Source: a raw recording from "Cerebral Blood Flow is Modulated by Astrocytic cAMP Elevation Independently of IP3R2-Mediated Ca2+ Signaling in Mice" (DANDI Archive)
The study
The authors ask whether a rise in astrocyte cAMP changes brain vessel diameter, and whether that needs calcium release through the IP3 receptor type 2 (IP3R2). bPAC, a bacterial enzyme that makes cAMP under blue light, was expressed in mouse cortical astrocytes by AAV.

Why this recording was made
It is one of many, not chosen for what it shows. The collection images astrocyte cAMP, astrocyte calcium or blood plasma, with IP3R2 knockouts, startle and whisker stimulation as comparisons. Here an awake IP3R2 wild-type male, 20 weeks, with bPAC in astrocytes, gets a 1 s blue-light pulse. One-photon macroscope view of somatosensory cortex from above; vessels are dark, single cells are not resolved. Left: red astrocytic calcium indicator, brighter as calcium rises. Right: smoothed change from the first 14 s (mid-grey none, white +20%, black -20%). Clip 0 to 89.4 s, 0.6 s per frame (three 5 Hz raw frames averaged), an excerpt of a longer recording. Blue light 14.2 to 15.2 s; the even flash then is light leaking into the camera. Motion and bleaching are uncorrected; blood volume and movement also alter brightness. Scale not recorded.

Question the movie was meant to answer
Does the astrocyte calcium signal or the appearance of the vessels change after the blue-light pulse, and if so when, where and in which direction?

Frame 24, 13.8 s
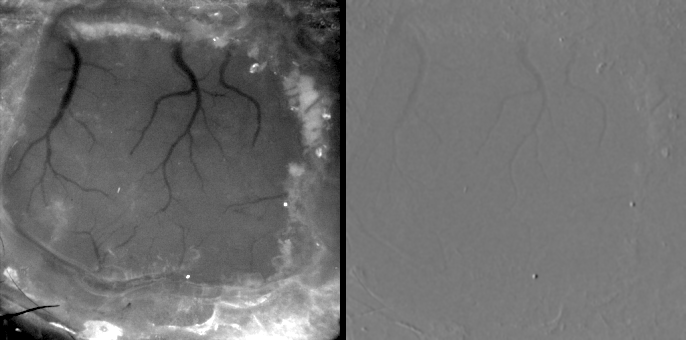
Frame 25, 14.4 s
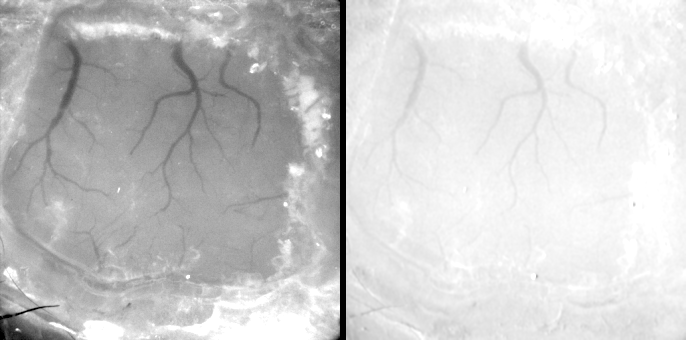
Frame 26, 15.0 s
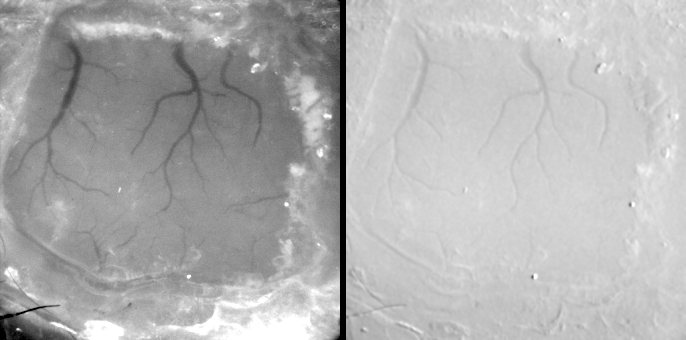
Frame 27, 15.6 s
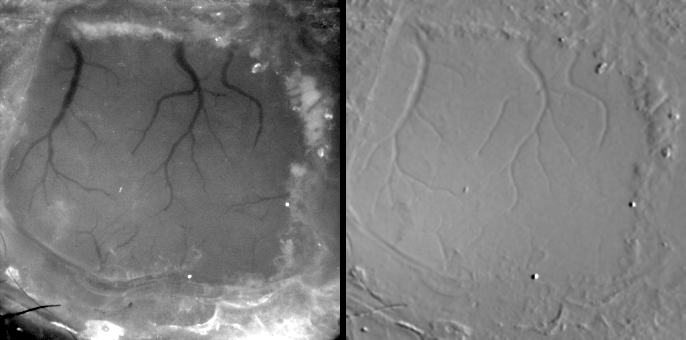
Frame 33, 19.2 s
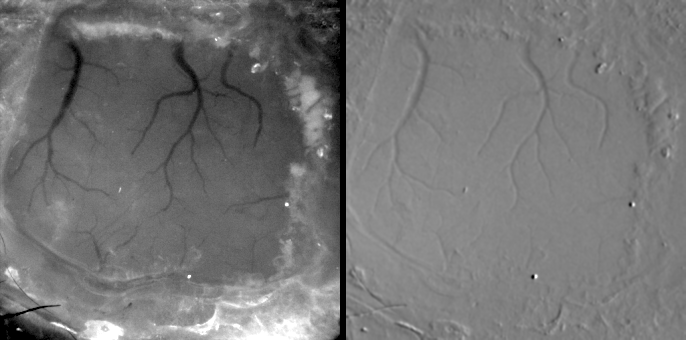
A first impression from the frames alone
Local astrocyte indicator rise that keeps growing after the blue light ends. Frames: once the leaked light has gone (15.6 s), this region is already 3 to 4% above baseline. It reaches about 5% at 16.2 to 17.4 s and falls by 19.2 s, while distant parenchyma gains about 2% and bone little. Similar head displacement at 2.4 to 4.8 s brought no such region. Established: red indicators of the R-GECO family can brighten after blue light, but that state decays and should be largest at light offset. Inference: growth after the light points to a cellular process, such as astrocyte calcium downstream of cAMP or of arousal, on top of any photophysics. The notes report a similar early rise in other trials, including one IP3R2 knockout, so IP3R2 may not be needed for this part.

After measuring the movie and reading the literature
Astrocyte signal keeps growing after blue light stops
In all five light-pulse recordings examined, a patch of mouse cortex carrying a light-driven cAMP enzyme and a red calcium dye in its astrocytes kept brightening just after a one-second blue flash ended, which a quickly fading dye artefact alone would not do, but no enzyme-free control exists here to show that the enzyme or calcium is the cause.

What is untested comes first. No bPAC-free mouse, calcium-insensitive red protein, dose series or unaveraged trace is available, so the cause of this signal is not shown.

What is seen is firm. After a 1 s blue pulse a patch of cortex stands 4.3% above its pre-light level at 15.6 s, 6.0% at 16.2 s, 6.1% at 16.8 s and 2.4% at 19.2 s. Its excess over distant parenchyma grows by 1.2 points after the light, with a frame-to-frame s.d. of 0.25, in nine of nine shifted ROIs. The excess grows in 5 of 5 light-pulse recordings, from three wild-type mice and one IP3R2 knockout, least securely in rec_79. Distant cortex grows as well in 5 of 5, so a diffuse component, perhaps arousal, lies under the local one.

Could processing make this? The 15.6 s frame averages raw frames after the light, and averaging a falling trace cannot make it rise. Averaging does hide events shorter than 0.6 s. The excerpt and display scaling do not affect adjacent frames of one ROI; registered and raw data agree.

Photoactivation is the known danger. R-GECO1 relaxes with half-lives below 1 s, so the second frame after the light should hold 48 to 64% of the first. The spot excess instead holds 112 to 134%. Photoactivation alone is therefore unlikely. A contribution is not excluded: the knockout shows a local excess already during the pulse, against my reading that the light period is empty. A slow state of an unnamed indicator also remains possible.

The patch is not merely where everything fluctuates most. Spot over distant is 1.5 to 4.0 in the light response but 0.89 to 1.39 in background fluctuations. Two movies lean slightly towards the spot, and a minor startle component lies on the same side, so arousal keeps a share. Dilation should darken the tissue, and vessel pixels show no consistent sign.

I commit to an astrocyte response, most simply calcium downstream of cAMP, at 55%. The nearest opened precedent is light-driven Gs signalling raising calcium in cultured astrocytes. New here are only timing and place in awake cortex.

The knockout shows the early rise but no tail at 25 to 40 s, while four of four wild-type recordings keep 28 to 63% of peak. With one knockout this is a lead only.

The source paper could not be opened. The record suggests that it reports the average response.

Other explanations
1. Fast photoactivation of the indicator alone, 0.07. For: blue light brightens R-GECO, jRGECO1a, RCaMP3; knockout shows local excess during light. Against: growth after offset, 5 of 5. As a contribution: 0.5.
2. An uncharacterised slow photophysical state, 0.07. For: indicator unnamed; RCaMP3 is described as having persistent photoswitching. Against: published traces decay after the stimulus; unequal trials.
3. Blue light acting without bPAC (heat, endogenous photoreception), 0.12. Against: no astrocyte calcium rise in naive mice under blue light, none without retinal in an RCaMP1.07 preparation.
4. Arousal or visual startle, 0.12 for the local patch; likelier for the diffuse part. For: head shift at the pulse; distant growth in 5 of 5; startle raises astrocyte calcium; in rec_71 and the knockout background fluctuations are somewhat stronger at the spot (1.28 to 1.39); the pre-light map of the main movie partly resembles the rise (r 0.67); a 2%-variance component of the startle movie is bright on the same side. Against: these gains are below the light-response ratio in every movie.
5. Blood volume, 0.04. Dilation should darken; rises of 6 to 30% are too large. Vessel and neighbour pixels: 4.9 v 4.4% here, vessels higher in 2 of 5 and lower in 3 of 5, so no consistent vascular pattern.
6. Motion, focus, bleaching, saturation, averaging, 0.03.

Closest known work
Nearest: PMC4169180 (opened, passages). Light on opto-beta2AR, a Gs receptor, raises calcium in cultured astrocytes; an adenylate cyclase blocker and a PLC blocker each abolish it, and it runs largely through released ATP. Same: cAMP pathway to astrocyte calcium by light. Different: receptor not cyclase, culture not awake cortex. What is left as new here: timing and place of a bPAC-era red-indicator response in vivo, including one IP3R2 knockout, cause untested.
Artefact precedents: PMC3586699 (opened, passages), R-GECO1 photoactivation, half-life 0.56 to 0.94 s; PMC13167472 (opened, passages), jRGECO1a and RCaMP3 photoswitching; PMC11095934 (opened, passages), RdLight1 in vivo, tau 0.4 to 0.5 s. Same light and red sensors; all decay after light.
PMC8019746 (opened, passages): 1 s blue pulse, RCaMP1.07 astrocytes, opto-Gq; retinal needed. PMC10487464 (opened, passages): opto-Gq calcium and blood flow. PMC5290324 (opened, passages): blue light dilates naive arterioles without astrocyte calcium. PMC6981284 (opened, passages): startle and astrocyte calcium. PMC5544736 (opened, passages): bPAC with a red cAMP sensor in HeLa cells. PMC12554215 (opened; the matches shown were in the reference list): red-light cyclase in cortical astrocytes. PMC13355343 (opened, passages): noradrenergic calcium and cAMP crosstalk in olfactory bulb astrocytes.

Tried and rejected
Likeness of the rise map to the first component of later frames and to the late humps (r 0.98 to 0.99 at 21.6 to 27 s, 0.90 at 37.8 s): not used as evidence of fresh cellular events, because those frames still hold the decaying rise. Map correlations in a check for the knockout (0.86, 0.87) are inflated by masked pixels set to zero; the ROI test in a check replaces them. Exponential decay fits: unstable in rec_79, not used. The tie to the branches of the thickest trunk: dropped, since the patch sits in a similar frame position in 4 of 5 movies, so beam position and injection site are not separated. 'No local excess during the light' as a general claim: dropped because of the knockout.

